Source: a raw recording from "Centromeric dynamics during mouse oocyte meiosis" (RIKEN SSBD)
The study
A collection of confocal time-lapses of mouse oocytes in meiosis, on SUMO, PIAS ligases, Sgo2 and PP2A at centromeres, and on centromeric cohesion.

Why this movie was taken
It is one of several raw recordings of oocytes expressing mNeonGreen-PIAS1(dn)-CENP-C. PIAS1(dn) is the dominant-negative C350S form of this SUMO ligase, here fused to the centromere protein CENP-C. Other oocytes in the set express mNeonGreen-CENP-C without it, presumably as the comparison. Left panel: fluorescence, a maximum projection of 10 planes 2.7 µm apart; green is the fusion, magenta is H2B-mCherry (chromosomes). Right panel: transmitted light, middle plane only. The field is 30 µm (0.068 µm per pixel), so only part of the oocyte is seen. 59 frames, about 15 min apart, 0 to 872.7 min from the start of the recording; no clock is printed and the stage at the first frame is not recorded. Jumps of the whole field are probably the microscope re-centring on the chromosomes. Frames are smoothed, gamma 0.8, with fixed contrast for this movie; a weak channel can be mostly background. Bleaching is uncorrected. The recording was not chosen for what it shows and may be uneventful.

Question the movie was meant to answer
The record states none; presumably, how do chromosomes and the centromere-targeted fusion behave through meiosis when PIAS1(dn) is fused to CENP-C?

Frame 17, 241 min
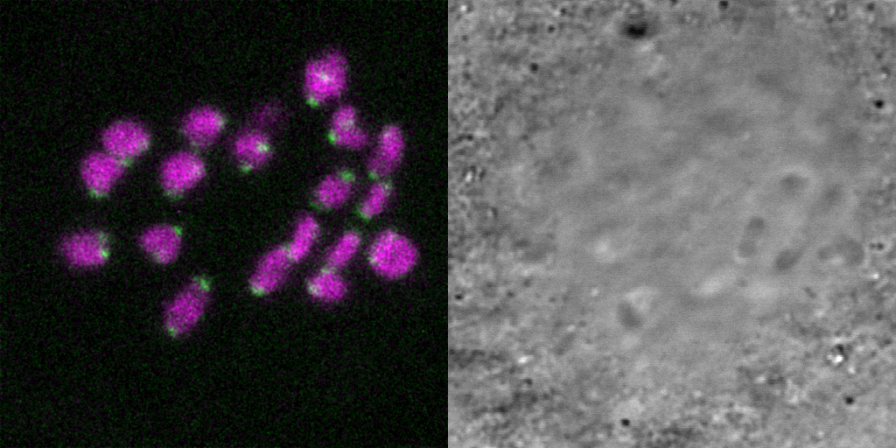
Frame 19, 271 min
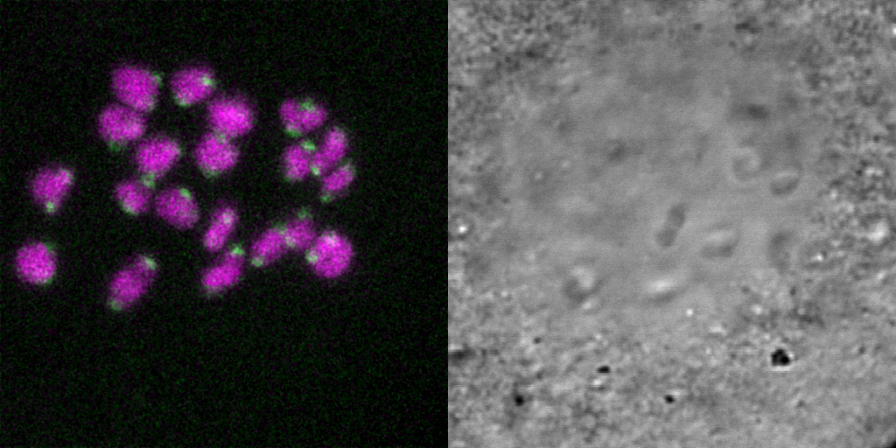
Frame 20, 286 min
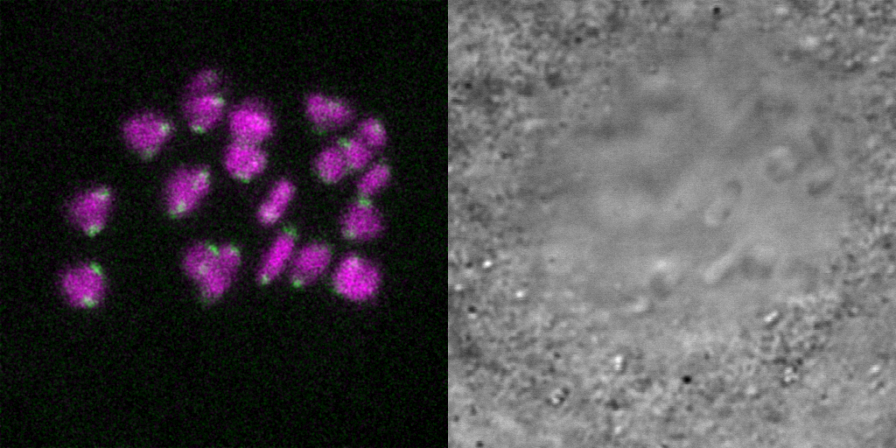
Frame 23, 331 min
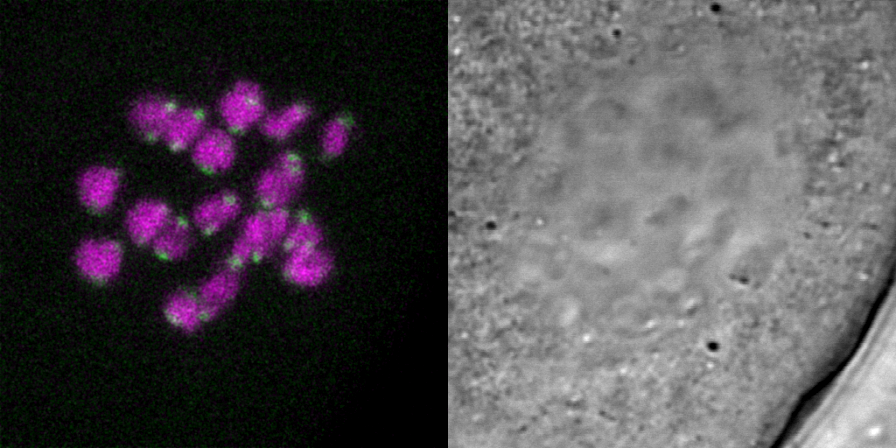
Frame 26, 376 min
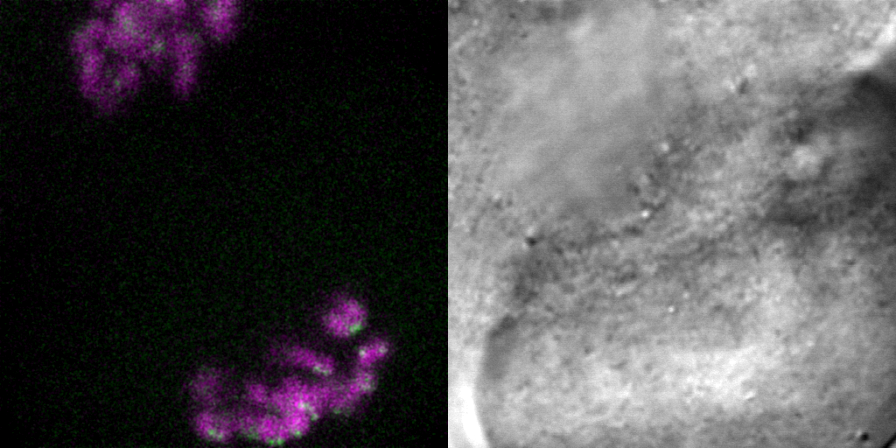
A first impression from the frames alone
Clean, synchronous anaphase I from a scattered, unplated set of bivalents. Seen: at 331-346 min the bivalents still occupy a group about 17 µm long along the shared axis, with no plate. By 361 min smaller bodies stream apart in two sets, and by 376 min the gap between the sets holds no visible laggard. Known: unaligned chromosomes often lack stable bipolar attachment, so ignoring them would normally leave laggards or bridges. Inference: many bivalents were probably bi-oriented while off the equator, so congression, not attachment, may be what is defective, and the checkpoint may have been satisfied or weak. At about 5.5 h after breakdown this is also early for mouse oocytes, and another PIAS1(dn) oocyte divided as early but after aligning.

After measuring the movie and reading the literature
Egg divides cleanly without a visibly flat plate
In one mouse egg cell (1 of the 3 dividing cells looked at) the paired chromosomes formed no visibly flat plate before splitting into two groups, but a loose plate seen at an angle could look the same in these flattened images.

Before the first meiotic division a mouse oocyte normally gathers its paired chromosomes into a plate across the spindle. The first reader saw one oocyte with centromere-tethered dominant-negative PIAS1 that seemed to divide cleanly from a scattered set. The test that would decide this, depth positions in the raw stacks with a spindle marker, cannot be run here; and a tilted-plate model that could be run only partly fits my reading.

What is seen: in 1 of 3 dividing oocytes no edge-on plate appears from 286 to 346 min, two sets are parting at 361 min, and the visible gap is empty at 376 min. Three details change. The 17 µm span is the cloud's diagonal; along the bivalent axis it is 15-16 µm, about its width. The cloud shrinks shortly before anaphase, its hull going from about 290 to 225 µm². And at 361 min bodies still fill the space between the sets, three near the middle, so the clean gap is established only later and only inside the field.

These are projections, and projection could have produced much of this. A control oocyte, L17, shows an edge-on plate, then a round cloud, then an edge-on plate again; its round phase matches this oocyte in shape ratio and roughly in centromere separation. The anaphase sets are no more drawn out than in two siblings that had plates.

Several measurements go the other way. The hull (225-242 µm²) exceeds control tilted plates (178-208). Axial spread at 316-331 min is larger than in the control, and the tilt model gives it a chance of 0.03-0.15 per frame, though the control's round frames strain the model too. The transmitted-light depth proxy is inconsistent and supports neither side. I therefore put a loose, tilted plate at 45% and true off-plate anaphase at 40%, with a plate missed between frames at 10%.

It did not repeat: 0 of 5 other movies. L22 and L13 divided after plates; L13 passed through the same cloud size before narrowing. Neither CENP-C oocyte opened divided, so "early" has no control, and any effect of PIAS1(dn), attachment or the checkpoint is untested.

The likely source, Ding et al. 2018, could not be opened. The nearest paper opened already reports that oocytes tolerate misaligned bivalents and shows unpaired chromosomes segregating without a plate. What might be new is a whole set of paired bivalents doing so, in one cell.

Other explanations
1. True off-plate anaphase: bivalents bi-oriented while still spread along the spindle (first reader's idea). About 40%. For: larger hull in 3 of 3 frames, larger axial spread in f22-23, tilt model strained, short focus separation if read as weak stretch. Against: hull had just contracted; f24 axial spread (3.5 µm) within L17's 3.0-3.7; anaphase sets no more spread than in 2 of 2 plated siblings. PIASdn L13 passes through the same cloud size (hull 204-229 µm² in f13-18) and then narrows (187, 168) before dividing, so main may simply have divided at an earlier stage of gathering.
2. A compact plate formed and split within the unsampled 15 min between 346 and 361 min. About 10%. Against: hull steady over f22-24 (225, 242, 226).
3. Other geometry, such as a bent or multipolar spindle. About 5%, untested.
Checkpoint weak or satisfied is a possible cause, not a rival geometry, and is untested. Timing does not single this oocyte out: anaphase at 346-361 min, against 331-346 in L22 and about 382-402 in L13, both plated.

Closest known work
NEAREST, opened at passages: PMC3898714. It states that meiosis I is unaffected by rare achiasmatic chromosomes or misaligned bivalents, and reports univalents or chromatids segregating without prior congression to a plate when the checkpoint is bypassed or cohesin cleaved. Same: chromosomes segregate in mouse oocyte meiosis I without a plate. Different: unpaired chromosomes, random segregation. Left as new if real: a whole set of paired bivalents parting without a plate and with no visible laggard, under centromere-tethered PIAS1(dn), n=1.
PMC12214816, opened at passages: MPS1 inhibition gives misaligned chromosomes and accelerated anaphase. Different: drug, attachment errors.
PMC5733479, opened at passages: review calling the oocyte checkpoint leaky, citing Gui and Homer 2012, Lane et al. 2012, Sebestova et al. 2012 (not opened; searches 26-27 did not return them).
PMC3220673, opened at passages: argues instead that few kinetochores suffice to keep the checkpoint active.
PMC5222697, abstract only: PIAS ligase promotes congression in C. elegans oocytes. Different: worm, ring complex.
PMC8094117, abstract only: budding yeast SUMO ligases stabilise biorientation for timely anaphase.

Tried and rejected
- Transmitted-light contrast as depth ruler: inconsistent, R² up to 0.55 in controls, direction does not match the bivalent axis. Not used as support.
- Tilted-plate forward model: strained by main f22-23 but also by the round L17 frames, so cannot decide.
- Focus pairing: 13-15 pairs per frame in main f22-24, favours parallelism by construction, some false pairs in dense plates. Parallel foci are therefore only a visual impression.
- Watershed counts: 17-23 bodies in f22-24, 39 in f25, over- and under-split; a 20:20 division is not shown.
- "Early" anaphase as a defect: siblings divide about as early, no CENP-C oocyte opened divides.

